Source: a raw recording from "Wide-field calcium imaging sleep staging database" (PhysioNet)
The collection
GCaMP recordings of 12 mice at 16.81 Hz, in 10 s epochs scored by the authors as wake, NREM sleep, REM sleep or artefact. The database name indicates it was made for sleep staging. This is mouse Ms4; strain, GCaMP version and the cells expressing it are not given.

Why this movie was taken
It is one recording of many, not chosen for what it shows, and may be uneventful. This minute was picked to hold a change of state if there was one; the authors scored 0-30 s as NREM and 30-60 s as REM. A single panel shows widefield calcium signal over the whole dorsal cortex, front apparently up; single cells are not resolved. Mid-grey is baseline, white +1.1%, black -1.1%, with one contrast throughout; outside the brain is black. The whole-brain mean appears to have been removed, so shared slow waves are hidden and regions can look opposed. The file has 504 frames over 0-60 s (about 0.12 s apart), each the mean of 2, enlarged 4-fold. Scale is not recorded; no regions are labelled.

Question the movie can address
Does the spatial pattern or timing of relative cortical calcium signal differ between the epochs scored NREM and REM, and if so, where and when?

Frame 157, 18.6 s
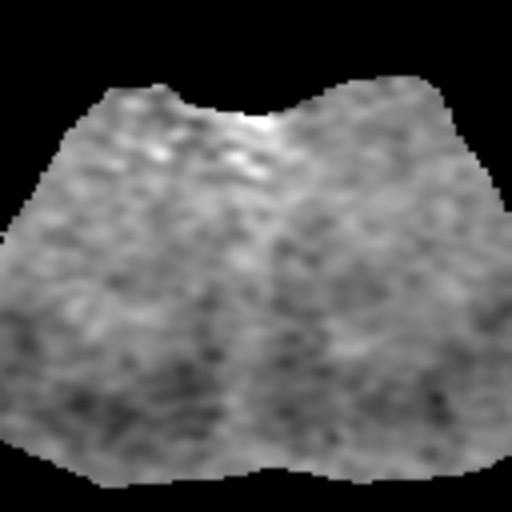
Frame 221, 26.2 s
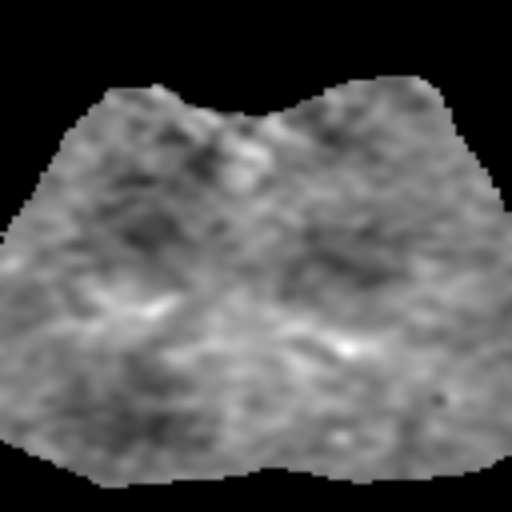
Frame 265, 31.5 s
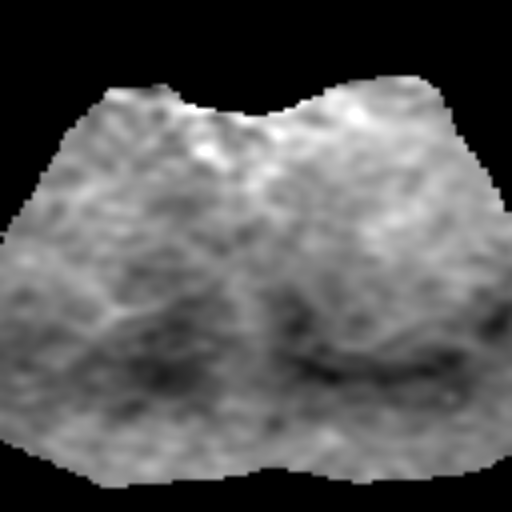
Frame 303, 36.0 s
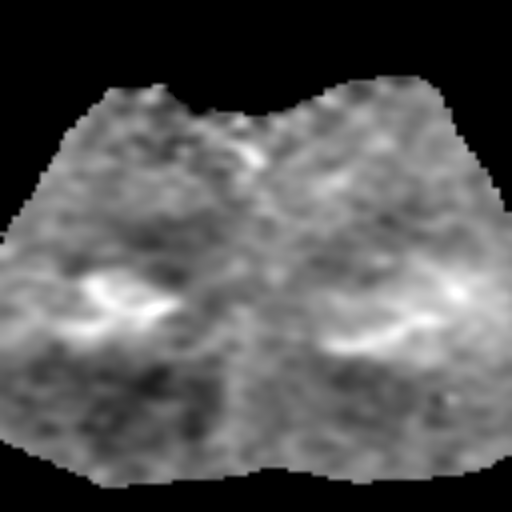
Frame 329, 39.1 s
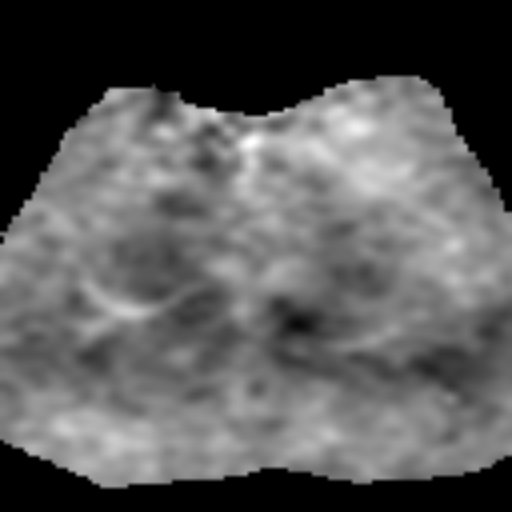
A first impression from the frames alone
Loss of frontal bursts and posterior takeover are two steps, neither at the scored boundary. Seen: strong frontal bursts thin out after about 15 s in scored NREM, with one isolated return at 35.2 s. Continuous posterior dominance starts only near 48 s, about 18 s into scored REM. Scoring in 10 s epochs blurs the boundary but is coarser than the lag by less than a factor of one. Inference: withdrawal of frontal slow-wave recruitment and recruitment of posterior networks may depend on different mechanisms, such as changing monoamine and cholinergic tone. Slow arteriolar dilation in REM could instead build part of the posterior signal. The earlier check of other recordings found a late shift in most but not a clean one in all.

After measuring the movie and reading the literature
Late posterior REM step; two-step claim not shown
In this one sleeping mouse recording the back of the cortex became dominant about 18 seconds after REM sleep was scored, but the frontal signal fell again at the same moment, none of four other recordings showed the proposed two-step order, and the cause of the delay cannot be tested without brain-wave recordings.

The decisive test, dating the transition from continuous EEG and muscle tone, cannot be run here, nor can haemoglobin correction. The tests that could be run went against the two-step claim: it repeats in 0 of 4 other NREM-to-REM recordings.

As a mouse passes from NREM to REM sleep, the leading cortical regions change. The first reader proposed that frontal bursts withdrew at about 15 s, during scored NREM, and posterior cortex took over at 48 s, well into scored REM.

The posterior step is real in this movie. Both hindmost areas rise from about -0.28% to +0.75% between 47.1 and 49.1 s and lead to the end. Its step exceeds phase-randomised surrogates (p<0.001), and image shift does not explain it.

The frontal step is not established. Peaks recur at 21.5-23.1 s as well as 35.2 s. Burst counts decline gradually, much of the apparent loss is a falling baseline, and fast frontal fluctuations keep their amplitude until about 30 s. One frontal break can be fitted at 10.8 s, but the largest is at 47.7 s, with the posterior rise. Whole-brain-mean removal can account for about half of that frontal fall (0.18 of 0.32-0.42%).

The lag does not generalise cleanly. Under the reader's criterion, continuous posterior dominance more than 10 s late, 0 of 4 other transitions repeat: in three, posterior led from before or within 4 s of scored REM; in Ms4_fc7 dominance was never sustained. A looser change point is late in 3 of 4, above chance in 2 of 4. Fast fluctuation falls before the posterior step here but after it in Ms4_fc7.

Published widefield imaging already shows occipital and retrosplenial dominance in REM, opposed to sensorimotor cortex, with REM-like flickers before REM and intermittent activation during it (PMC9653484); similar flickers occur here at 16-28 s. A mouse electrode study describes 10-30 s of early REM in which cortex keeps slow waves (PMC13357931). Blood volume rises before REM, posterior first, but arteriolar dilation takes tens of seconds.

I favour one uneven entry into REM (about 45%); a boundary scored too early (25%) and a first phasic-REM episode (20%) remain open. That 30-47 s is asynchronous REM is inference. Monoamine and cholinergic mechanisms are untested. What is left as new is the 18 s timing in one recording; the record is silent on it, and no source paper was found.

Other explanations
1. Scored boundary too early here, true REM starting near 45 s: about 25%. For: opponent maps 30-45 s; the 18 s lag is not general. Against: 18 s is nearly two epochs; fast fluctuation falls at 38.7 s. A fixed offset for the dataset is not favoured: in Ms4_fc8 the signal begins changing near 30-32 s, though it reverses only at 36-40 s.
2. First phasic-REM or pontine-wave episode after a tonic start: about 20%. For: occipital/retrosplenial activation is intermittent and higher in phasic REM; two humps near 50 and 54.5 s. Against: no eye or face data; posterior lead lasts 12 s.
3. Haemodynamics as main cause of the posterior step: about 5%; as contributor to slow drift, likely. For: vessel-branch contrast goes from -0.62 to +0.81 across the minute; pre-REM blood volume rises first in retrosplenial cortex. Against: broad 2 s rise versus arteriolar dilation over tens of seconds in REM. No correction test possible.
4. Two separate mechanisms (monoamine, cholinergic): about 5%. Neither is measured; 0 of 4 repeats; frontal and posterior steps coincide.
5. Mean removal making the frontal fall at 48 s: partial. The rising area (25% of the mask) would by itself push the rest down 0.18%; observed frontal fall is 0.32-0.42%. About half can be an artefact of processing; the remainder looks like a real relative fall, also seen mid-laterally.

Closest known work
Nearest: PMC9653484 (opened): mouse widefield calcium; occipital/retrosplenial dominance in REM, opposed sensorimotor network, REM-like flickers in NREM, rise in the 20 s before REM, global signal also removed. Captions of Fig. 4b,d and Fig. 6a,d suggest single traces like this one (figures not seen). Differs: rise leads scored REM; here sustained dominance lags it; separate frontal and posterior change points not reported in the parts read.
PMC13357931 (opened): asynchronous REM lasting 10-30 s with cortical slow waves or spindles. Differs: electrodes, no cortical map.
PMC13408869 (opened): pre-REM blood-volume rise beginning about 50 s ahead, retrosplenial first, anterior about 15 s later. Differs: vascular.
PMC7758068 (opened): slow arteriolar dilation at NREM-to-REM. Differs: vascular.
Left as new: only the timing in this one recording, posterior dominance 18 s after the scored boundary.

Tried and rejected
Rejected as cause of the posterior step: repeated frames, saturation, brightness drift, ROI placement, image shift (shifts of up to 1 decoded pixel are fitted before 30 s, at 15 and 25 s, where the pattern itself is changing, so motion may contribute to the early drift).
Rejected as a measure of burst loss: a fixed 0.3% threshold, because it follows baseline.
Excerpt check: pixel means over the minute are not zero (spatial sd 12-26 grey levels), so the zero line was not forced by the 60 s excerpt; but the excerpt ends at 60 s, so later reversal is unseen. Averaging of 2 frames cannot create an 18 s delay. A single change-point fit always returns a time, hence the surrogates.
Independent REM template from Ms4_fc8: kept for this movie, but it fails in Ms4_fc7, so it is not a general detector.
First registration attempt in a check failed on a software argument and was redone as a check.
Ms1 and Ms2 ROIs were placed by eye without an atlas. Not possible: EEG/EMG alignment, haemoglobin correction, eye movements, undoing mean removal.

